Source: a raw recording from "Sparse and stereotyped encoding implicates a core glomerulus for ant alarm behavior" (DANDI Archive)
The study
The authors image odour-evoked calcium signals in the antennal lobe, the brain's first smell centre, of living clonal raider ants (Ooceraea biroi). They ask how alarm pheromones are represented across its glomeruli and how alike this is between individuals.

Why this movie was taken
It is one of many recordings in which an ant gets one odour (alarm pheromone, general odorant or paraffin oil control); it was not chosen for what it shows. A worker 97-104 days into adulthood expresses GCaMP6s (ObirOrco-QF2, 15xQUAS-GCaMP6s) in olfactory sensory neurons; their axons end in glomeruli, which brighten as calcium rises. 3% 6-methyl-5-hepten-2-one is given from 2.3 to 7.3 s. Two-photon, right lobe; up is lateral and right anterior, but the picture may be rotated or mirrored. 40 volumes, about 1.2 s apart, 0-47.18 s; 0.385 µm per pixel, each panel about 148 µm wide. Left: fluorescence, dim planes brightened. Right: rise over the first two volumes, black 0% or less to white +150%; falls are not shown. Both are maximum projections of 8 of 33 planes (35-140 µm deep), so depth is lost. Sideways shifts were corrected; depth drift and bleaching were not. Movement can cause speckle, patches or bright edges at right.

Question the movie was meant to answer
Does fluorescence in the lobe change around the odour, and if so where, when and for how long?

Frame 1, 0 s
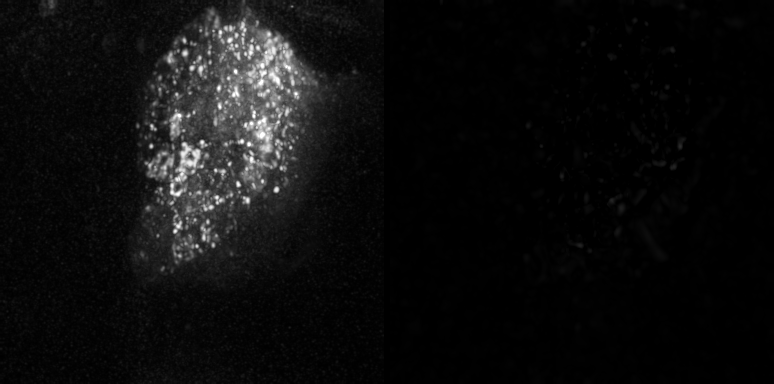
The antennal lobe is waiting for its odour, its sensory axons carrying only resting calcium. Olfactory sensory neurons in the antenna send their axons here, and in insects those expressing the same receptor generally converge on one glomerulus, where they synapse onto projection neurons and local interneurons. Clonal raider ants have about 500 glomeruli, of which only a small fraction respond to alarm pheromones (PMC11265976), so an odour's identity can be carried by which few become active. When an odorant opens the Orco-containing receptor channels, spikes reach the terminals, calcium enters through voltage-gated channels and GCaMP6s brightens. The ketone about to be given, 6-methyl-5-hepten-2-one, is an alarm pheromone in a small number of ant species (PMC6153775); the blend identified in this species is 4-methyl-3-heptanone and 4-methyl-3-heptanol (PMC9941220). The test is whether the ketone recruits a few glomeruli or much of the lobe.

GCaMP6s already outlines the lobe, with dense bright puncta over a fainter neuropil and some ring-like clusters at one margin. The puncta are probably axonal swellings or terminals, though reporter aggregates or autofluorescent granules in an ant about 100 days old could contribute. The rise map is nearly empty, as expected because this volume helps define the baseline; its faint flecks are compatible with noise or slight movement. Resting brightness also reflects how much reporter each axon holds, so it does not show which glomeruli are active.

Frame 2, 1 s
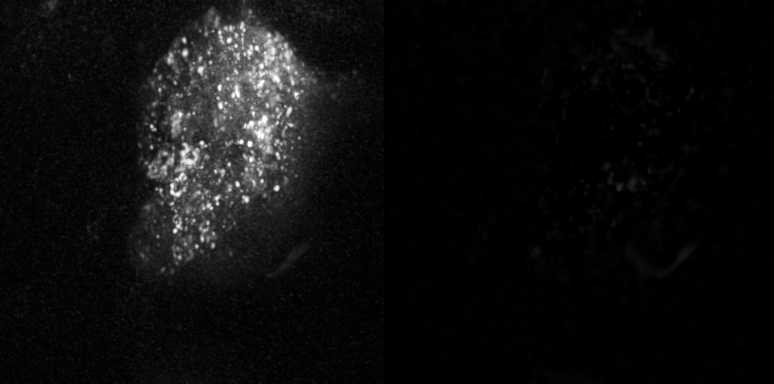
The sensory axons are still at rest, with the odour more than a second away, and no glomerulus shows a convincing calcium rise. The same puncta and ring-like clusters persist, with only small differences in brightness and outline. The faint rises are scattered and have moved to other places since the first volume, as noise or slight tissue movement would produce. Spontaneous spiking in the sensory neurons could add to this flicker, but two volumes cannot separate it from movement. Both volumes define the baseline, so they show how much the signal varies without odour, and a real response should exceed this.

A faint curved band appears just outside the lobe, beyond the punctate neuropil. It is probably not a glomerular response; a trachea or sheath shifting into the imaged depth, perhaps as the living brain pulses or moves, is a likelier guess.

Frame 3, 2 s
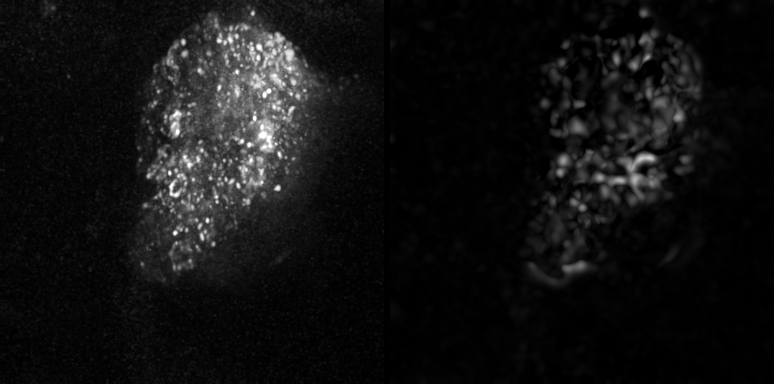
The brain has probably shifted in depth just as the ketone is switched on, so this first burst of change cannot be read as a glomerular response. The sensory terminals do not simply brighten in place. Many puncta fade or disappear, while others and new ring-like outlines appear, as if different layers of the lobe had moved into the imaged planes. The rises are scattered through the whole lobe as small patches, with the strongest forming branching arcs across its middle and a crescent along one end, shapes better explained by displaced boundaries than by filled glomeruli.

The ant may have moved its head or antennae, or muscle or haemolymph pulsation may have pushed the brain. In another recording of this ant with the same ketone, the lobe jumps at the same volume, so the airflow switch or the ant's reaction to it could be the trigger, although no paraffin oil trial is available to test this. Early calcium entry could be hidden here, since the ketone began at 2.3 s, about when this volume was taken. A real response should persist as rounded, glomerulus-sized rises once the tissue settles.

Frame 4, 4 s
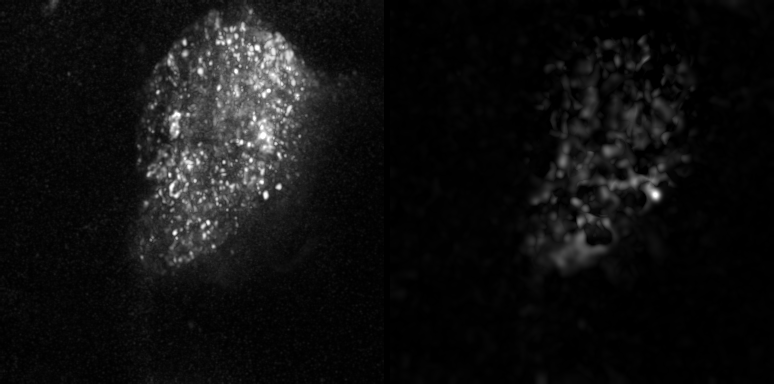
The antennal lobe is now just over a second into the ketone, yet its sensory terminals show no clear glomerular response, and the brain is probably still displaced. Most rises are no stronger than before. The crescent at the lobe's narrow end has given way to a diffuse patch, and the branching arcs have thinned to a line, so neither has held its shape as an active glomerulus should. The ring-like clusters at that end have faded while other puncta appear, which fits a different depth being sampled.

The exception is one compact spot at the lobe's margin, now the strongest rise. It coincides with a punctum that was inconspicuous a volume ago, beside another that was already bright. Calcium could be entering a few odour-driven axon endings there, but the spot is only a few micrometres wide, and dark, bright-rimmed patches nearby suggest shifting tissue. A swelling carried into the imaged planes is therefore at least as likely; persistence alone will not separate the two, but a decline after odour offset would favour calcium.

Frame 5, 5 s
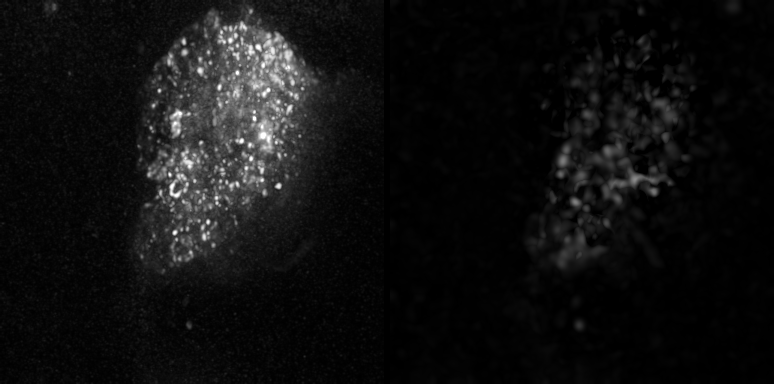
The sensory terminals still give no convincing response more than two seconds into the ketone, and the brain seems to be settling back toward its resting depth. The compact marginal spot has largely collapsed within one volume, and its punctum has vanished from the fluorescence while the one beside it remains. The odour is still on, so a swelling slipping out of the imaged planes explains this better than calcium in odour-driven endings, although a brief burst of spikes cannot be excluded. A ring-like cluster at the opposite margin is sharper again, the faint curved band outside the lobe is back, and the dark, bright-rimmed patches have shrunk, all consistent with tissue returning.

What persists is weaker: the branching line across the lobe, and a few rounded patches near it and along one margin. The line is too thin and irregular for a filled glomerulus and probably marks residual displacement. The rounded patches could be modest calcium rises, but they do not stand out enough to say so.

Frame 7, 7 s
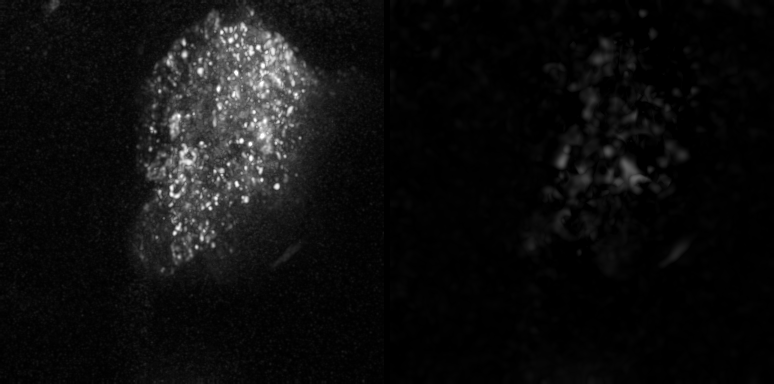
One small region of the mid-lobe may be taking up calcium late in the ketone pulse, but most of the sensory terminals still show no clear response. Where the branching line ran, a rounded rise several micrometres across appeared about four seconds into the odour. It is now dimmer, drawn out and merged with what is left of the line. That size could fit a small glomerulus or part of one, and a late start does not count against it: in other recordings of this series glomeruli begin to brighten only about 6-13 s into the trial, so odour probably takes seconds to act. However, its changing outline and its fading before the odour stops make displaced tissue at least as likely.

The steadier candidates are a small patch at the lobe's margin and a rounded one near its middle, which have kept their places since 5 s. Neither grows while the ketone continues.

The tissue is still returning toward its resting depth. The ring-like cluster that was sharp at 0-1 s and lost during the displacement is sharp again, and the curved band seen outside the lobe at 1 s is back.

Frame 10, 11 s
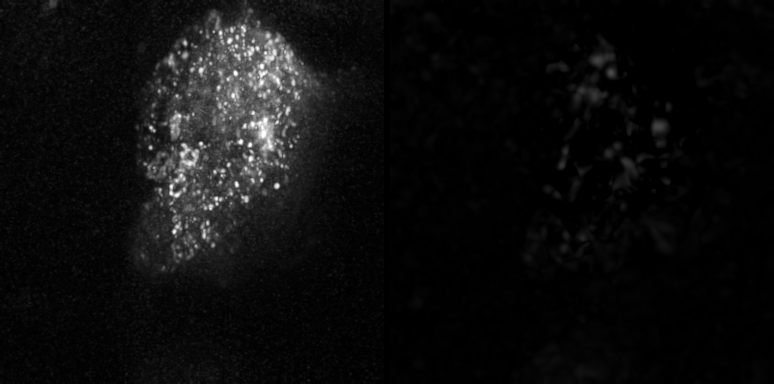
One glomerulus-sized group of sensory terminals near the lobe's margin now shows a rise that tissue movement does not readily explain, about four seconds past the end of the ketone. The rounded rise, about 6 µm across, appears only in the latest volume. It lies over a terminal cluster that has become about 15% brighter than at 8 s relative to the rest of the lobe, while the tissue around it has hardly changed position. The delay is compatible with odour: in other recordings of this series glomeruli first brighten about 6-13 s into the trial, and the same laboratory takes its peak response from volumes 9-14, roughly 10-16 s at this imaging rate (PMC11265976). Spontaneous firing, or a cluster slipping into the imaged planes, cannot be excluded from one volume; whether it lasts will help decide.

Elsewhere the rises have become fewer and weaker. The marginal and mid-lobe patches dim slowly in place. Emptying of calcium from odour-driven terminals could do this, but the mid-lobe patch was already fading before offset. The band outside the lobe also disappeared within one volume, so tissue was still moving just as the odour stopped, and the decline cannot be credited to odour removal alone.

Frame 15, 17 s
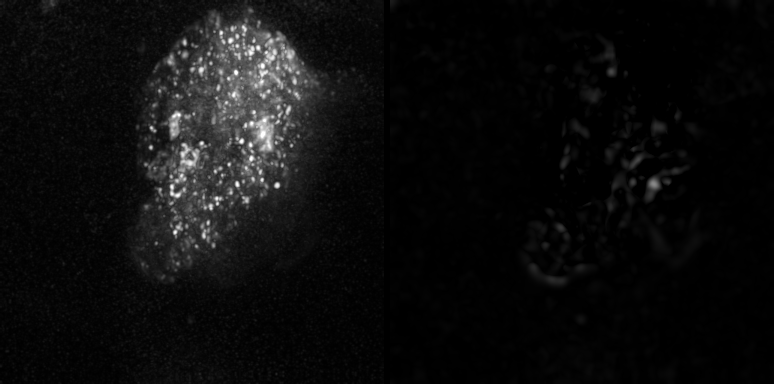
The antennal lobe rocks between a few recurring positions, while one glomerulus may be holding a weak delayed response. The rise over the terminal cluster weakens, nearly disappears by 15 s, returns in the same place at 16 s and weakens again. In the fluorescence, however, the cluster does not fall back to rest: relative to the lobe it stays about 8-18% brighter throughout, as a modest calcium rise seen through moving tissue would. A fainter patch in the lobe's broad end brightens gradually to 12 s and then fades slowly, a smooth course that could also be calcium.

The other rises behave differently. A compact spot with a thin tail near the lobe's margin appears and, most clearly at 13 s, so do a crescent around the narrow end and a faint band outside the lobe. The spot and crescent collapse and come back together at 17 s.

Calcium in terminals cannot easily explain a crescent tracing the lobe's edge or a band beyond it, so tissue moving in and out of the imaged planes is the better account for these, perhaps driven by muscle or haemolymph pumping. The crescent resembles the one at 2 s, which supports reading that early burst as movement too. Firing within the compact spot remains possible, but it comes and goes with the crescent.

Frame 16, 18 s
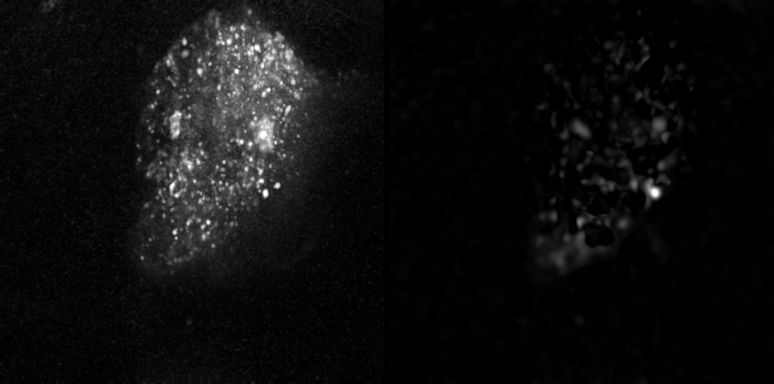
The lobe appears to be repeating, about 11 s after the ketone ended, the displacement seen around odour onset, which weakens the case for an odour response at 2-4 s. At 2-4 s a crescent at the narrow end gave way to a diffuse patch, while a compact marginal spot became the strongest rise beside dark, bright-rimmed patches. The same sequence has now occurred within one volume: the crescent has dissolved into a diffuse patch, and the spot has sharpened over a punctum that became bright next to an already bright neighbour. I had left open calcium entry into a few odour-driven endings at 4 s; a swelling carried into the imaged planes now looks clearly more likely.

The terminal cluster behaves differently. With the surrounding tissue back almost exactly where it was at 4 s, the cluster is about 10-20% brighter than it was then, so position alone does not account for its rise, and calcium entering the endings of that glomerulus is becoming likelier. A second rounded rise, across the lobe from it, has also strengthened, but it was similarly raised during the first displacement and may simply follow the shift.

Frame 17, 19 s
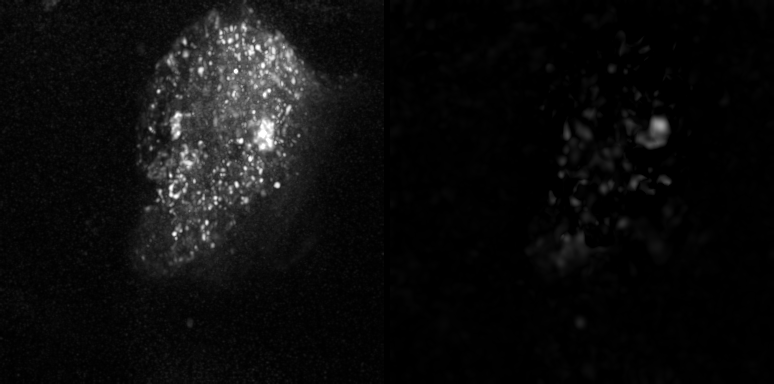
One glomerulus near the lobe's margin has probably taken up calcium, about 12 s after the ketone ended, and it is the best candidate for a delayed odour response. The rise over the terminal cluster has grown to roughly 10 by 12 µm, including a curved lower rim, and averages about 60% at its centre. In the fluorescence the core of the cluster is about 40% brighter than at rest relative to the lobe. Meanwhile the compact marginal spot has collapsed, the diffuse patch at the narrow end is fading and the dark patches are shrinking, as expected if the tissue is leaving its displaced position. Calcium entering many endings that converge on one glomerulus would explain growth here while rises elsewhere weaken.

The lateness fits this preparation. In another recording of the same ant with the same ketone, the same cluster brightens from about 10 s and stays bright for more than 20 s, and in two other ants given this ketone one glomerulus in a similar place rises from about 8-12 s. A link to the ketone is therefore plausible but unproven, because no paraffin oil trial is available and a cluster in this place was already bright before another odour. A shift in depth may still add to the rise.

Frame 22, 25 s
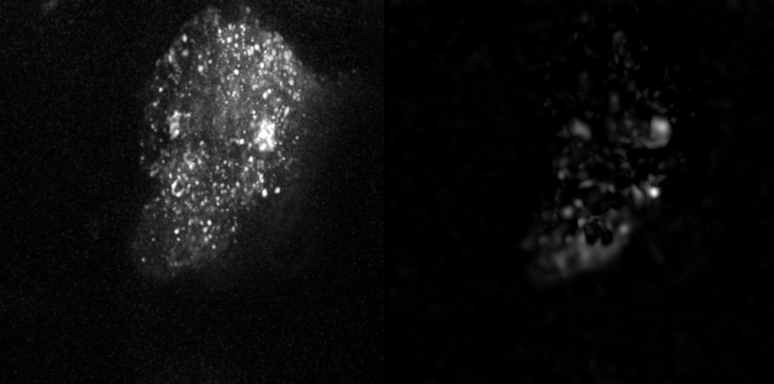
The glomerulus at the terminal cluster keeps its rise for about six seconds, as sustained firing or slow clearance of calcium would, while the lobe goes on rocking around it. Relative to the lobe, the core of the cluster stays about 25-45% above rest from 19 to 25 s and is brightest at 25 s. Its dip at 22 s is probably a change of imaged depth, since it recovers within one volume. Where the surrounding tissue matches a volume taken before 11 s, the cluster is still about 20% brighter than it was then, so a lasting depth change alone does not explain it. A slow, plateau-like rise is also what the same ant shows to this ketone in another recording.

Most other rises follow the movement. The departure from the displaced position noted at 19 s was brief: by 21 s the marginal punctum reappears beside its neighbour and the diffuse rise at the narrow end returns. Both weaken by 23 s and are strong again at 25 s. They do not move in strict step, since the spot recovers at 24 s while the narrow end is still weak, so the tissue may be tilting or deforming as well as shifting. The rounded rise across the lobe from the cluster persists more weakly and could belong to this movement.

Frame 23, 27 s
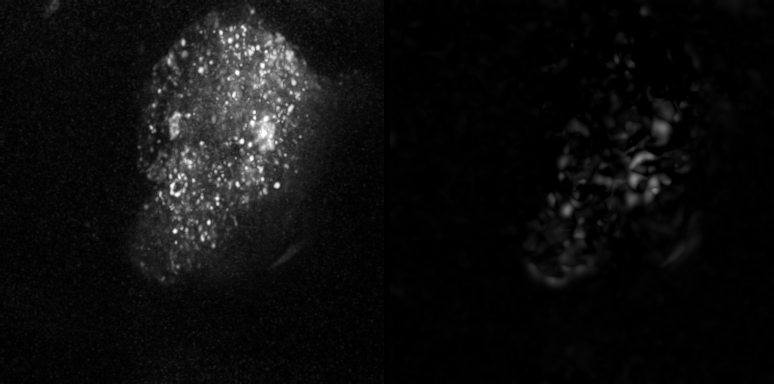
The lobe has swung within one volume to another of its recurring positions, about 19 s after the ketone ended, and the responding glomerulus dims with it without returning to rest. The diffuse rise at the narrow end gives way to a crescent along that end, reversing the order seen at 2-4 s and 17-18 s, as expected if tissue passes back through the same depths. The compact marginal spot disappears again, and the band outside the lobe returns, now visible in the fluorescence itself. That band is probably a trachea or sheath, not sensory axons.

The terminal cluster's rise weakens and loses its curved lower rim during the swing. Its core is still about a third brighter than at rest, whereas in the crescent-bearing volumes at 2, 13 and 17 s it was only about 8-14% brighter, so the glomerulus probably still holds raised calcium and the swing merely shows less of it. Below it, an arc about 10 µm long and several smaller patches appear together. Activity there is possible, but their abrupt onset with the swing favours bright terminals being carried into the imaged planes.

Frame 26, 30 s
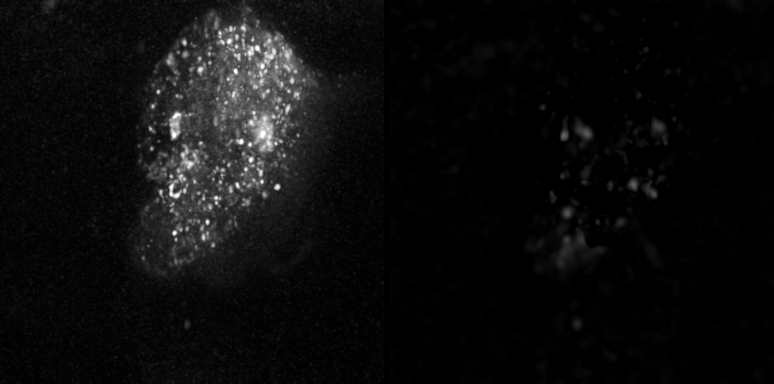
The lobe now swings between its two main positions from one volume to the next, probably through mechanical pumping or muscle activity, while two groups of terminals carry slower changes of their own. The crescent and the band outside the lobe give way at 28 s to the diffuse patch, return together at 29 s and are gone again at 30 s. A faint spot well outside the lobe does the reverse, appearing only at 28 and 30 s. With one volume every 1.2 s, the true rhythm could be faster than this alternation.

The terminal cluster's rise is strong at 28 s, nearly vanishes at 29 s and partly recovers. Those jumps are too abrupt for calcium and follow position, but underneath them the cluster remains about 16% above rest even when dimmest, lower than at 19-25 s, so its calcium may be declining. Across the lobe, an elongated cluster beside the rounded rise begins to brighten from volume to volume, and a small tailed spot marks its lower end.

The arc below the terminal cluster survives the first swing and vanishes only at 29 s, so local deformation or brief firing remains possible there. One rounded rise, about 5 µm across near the narrow end, persists in both positions, so it depends less on this swing, but a lasting offset from baseline could also hold it there.

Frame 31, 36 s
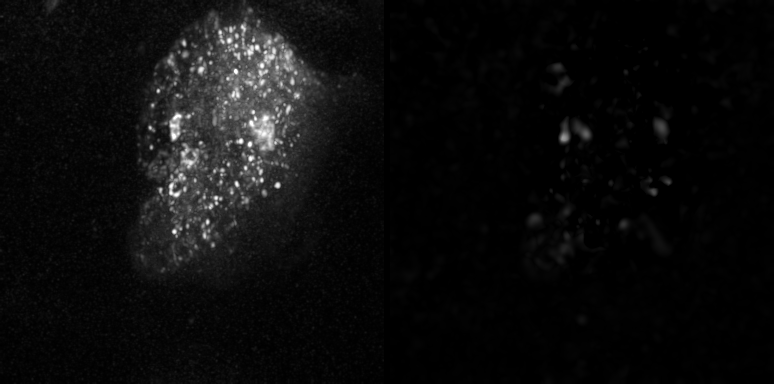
A second group of sensory terminals has probably raised its calcium, although about 24-29 s after the ketone ended nothing ties it to the odour. The elongated cluster under the tailed spot, about 5 by 11 µm, jumps to roughly 40% above rest at 31 s and stays there to 36 s. It keeps its outline and texture while the tissue around it shifts, so calcium held in a small glomerulus or part of one is likelier than a lasting depth offset. In another recording of the same ant, this cluster starts bright and then dims after the ketone, so its level seems to wander. Its rounded neighbour varies more and may partly follow movement.

Movement continues around both clusters. At 31 s the terminal cluster regains the curved lower rim it had at 19 s, just as a curved rise spreads across the narrow end; both fade within one volume, although the terminal cluster stays above rest in the fluorescence. At 34 s branching arcs cross the mid-lobe and vanish by 35 s. They resemble those at odour onset, so this repeat without odour further supports movement as the cause of that early burst. The rounded rise near the narrow end weakens by 36 s, as another appears about 12 µm away. A patch near the lobe's margin beyond the tailed spot lasts from 35 to 36 s, too briefly to separate firing from movement.

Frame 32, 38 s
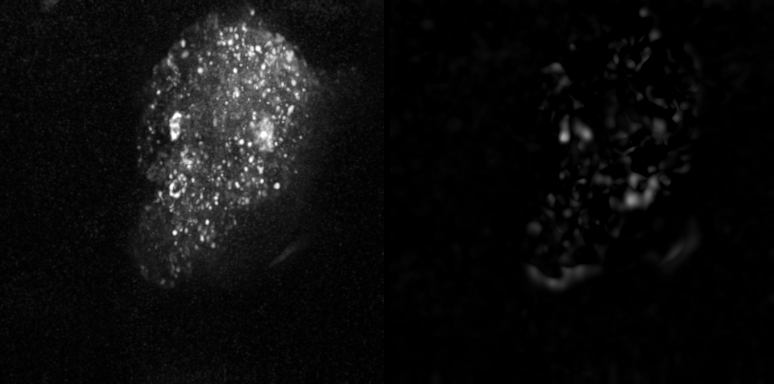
The lobe swings again, about 31 s after the ketone ended, and most new rises are better explained by its tissue moving than by its sensory axons firing together. Within one volume the crescent re-forms around the narrow end and the band outside the lobe returns in the fluorescence itself, while small irregular rises scatter across the lobe and a nearby ring-like cluster becomes a sharper closed ring.

The strongest new rise is a group of patches roughly 15 µm across below the terminal cluster, where only two small spots lay at 36 s. An arc and patches appeared below that cluster with the 27 s swing too, so bright terminals carried into the imaged planes are likely; firing in one or two glomeruli remains possible.

The two active-looking clusters depend less on this displacement. The terminal cluster's rise becomes less sharply outlined, but its core stays about 20% above rest, and the elongated cluster under the tailed spot continues to brighten, to about 50% above rest. Sustained calcium in their endings explains that better than the swing does.

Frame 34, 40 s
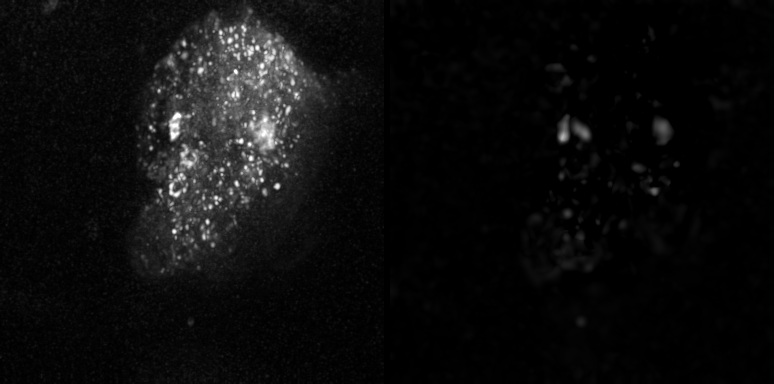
The lobe swings back over two volumes, about 33 s after the ketone ended, and most of the rises seen at 38 s disappear with the displacement. The crescent at the narrow end is gone by 39 s, while the band outside the lobe lasts until then and is nearly gone at 40 s, so different parts of the tissue return at different times.

The patches below the terminal cluster, where I left firing possible, lose their strongest part within one volume, become a thin branching line at 39 s, then shrink to small spots. That is abrupt for GCaMP6s decay, and a similar line crossed the lobe at 4-5 s, which further supports movement there.

At 40 s the terminal cluster's rise recovers as a rounded patch roughly 10 µm long, just as the faint spot well outside the lobe returns. Both also appeared together at 28 s, so position modulates how much of the cluster is seen. Its core nevertheless stays about 20-30% above rest in both volumes, so some calcium probably remains. The elongated cluster under the tailed spot holds steady at about 50% above rest through the swing, as sustained calcium would.

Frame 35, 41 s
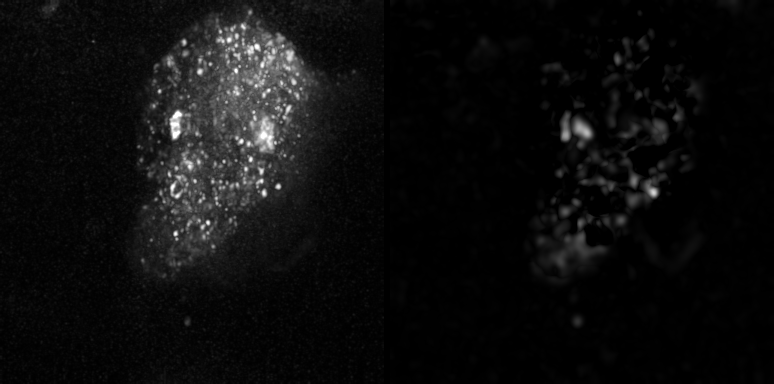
The lobe returns to the displaced position seen at 4 and 18 s, now about 34 s after the ketone ended, so most rises again come from terminals being carried rather than excited. The compact marginal spot strengthens over the same punctum beside its bright neighbour, the diffuse patch at the narrow end returns, and dark, bright-rimmed patches open among branching rises across the mid-lobe. This odour-free repeat further undercuts an odour response at 4 s.

The terminal cluster's rise breaks into irregular patches, yet the cluster is still about 10-20% brighter than it was in this position at 4 s, much as at 18 s, so a residue of its calcium rise probably persists. The faint spot well outside the lobe remains, now displaced by about a micrometre, and the band outside faintly returns. The spot and band can therefore occur together, so my two-position alternation at 30 s was too simple; tilting or stretching is probably involved.

The elongated cluster under the tailed spot reaches about 60% above rest, its highest so far. Its rounded neighbour brightens too, but that coincides with the shift and need not be extra calcium.

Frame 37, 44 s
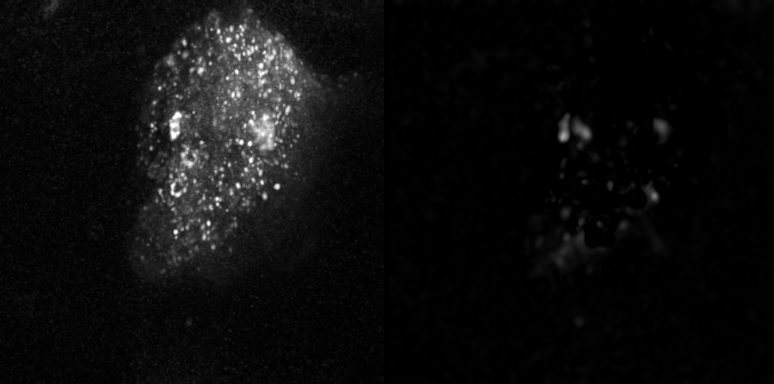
The lobe leaves the displaced position about 36 s after the ketone ended, and most rises collapse with it, as passively carried terminals would. The excursion first peaks at 42 s, when the compact marginal spot is brightest, a branching line crosses the mid-lobe and the band outside the lobe sharpens in the fluorescence itself. By 44 s the band has almost gone, the line has broken into specks and the marginal spot has dimmed, although a weak diffuse patch remains at the narrow end, so the return is incomplete.

The terminal cluster's rise regains a compact, rounded shape about 10 µm long as the faint spot well outside the lobe reappears weakly. This pairing also occurred at 28 and 40 s, so position sets how sharply the cluster appears, but its core stays about 20% above rest in both volumes, well below its level at 19-25 s. That fits slow, incomplete clearance of calcium from the glomerulus.

The elongated cluster under the tailed spot stays nearly 60% above rest while the tissue shifts, so sustained calcium remains the better reading there. Its rounded neighbour fades below its 41 s level, so that brightening probably came from the shift.

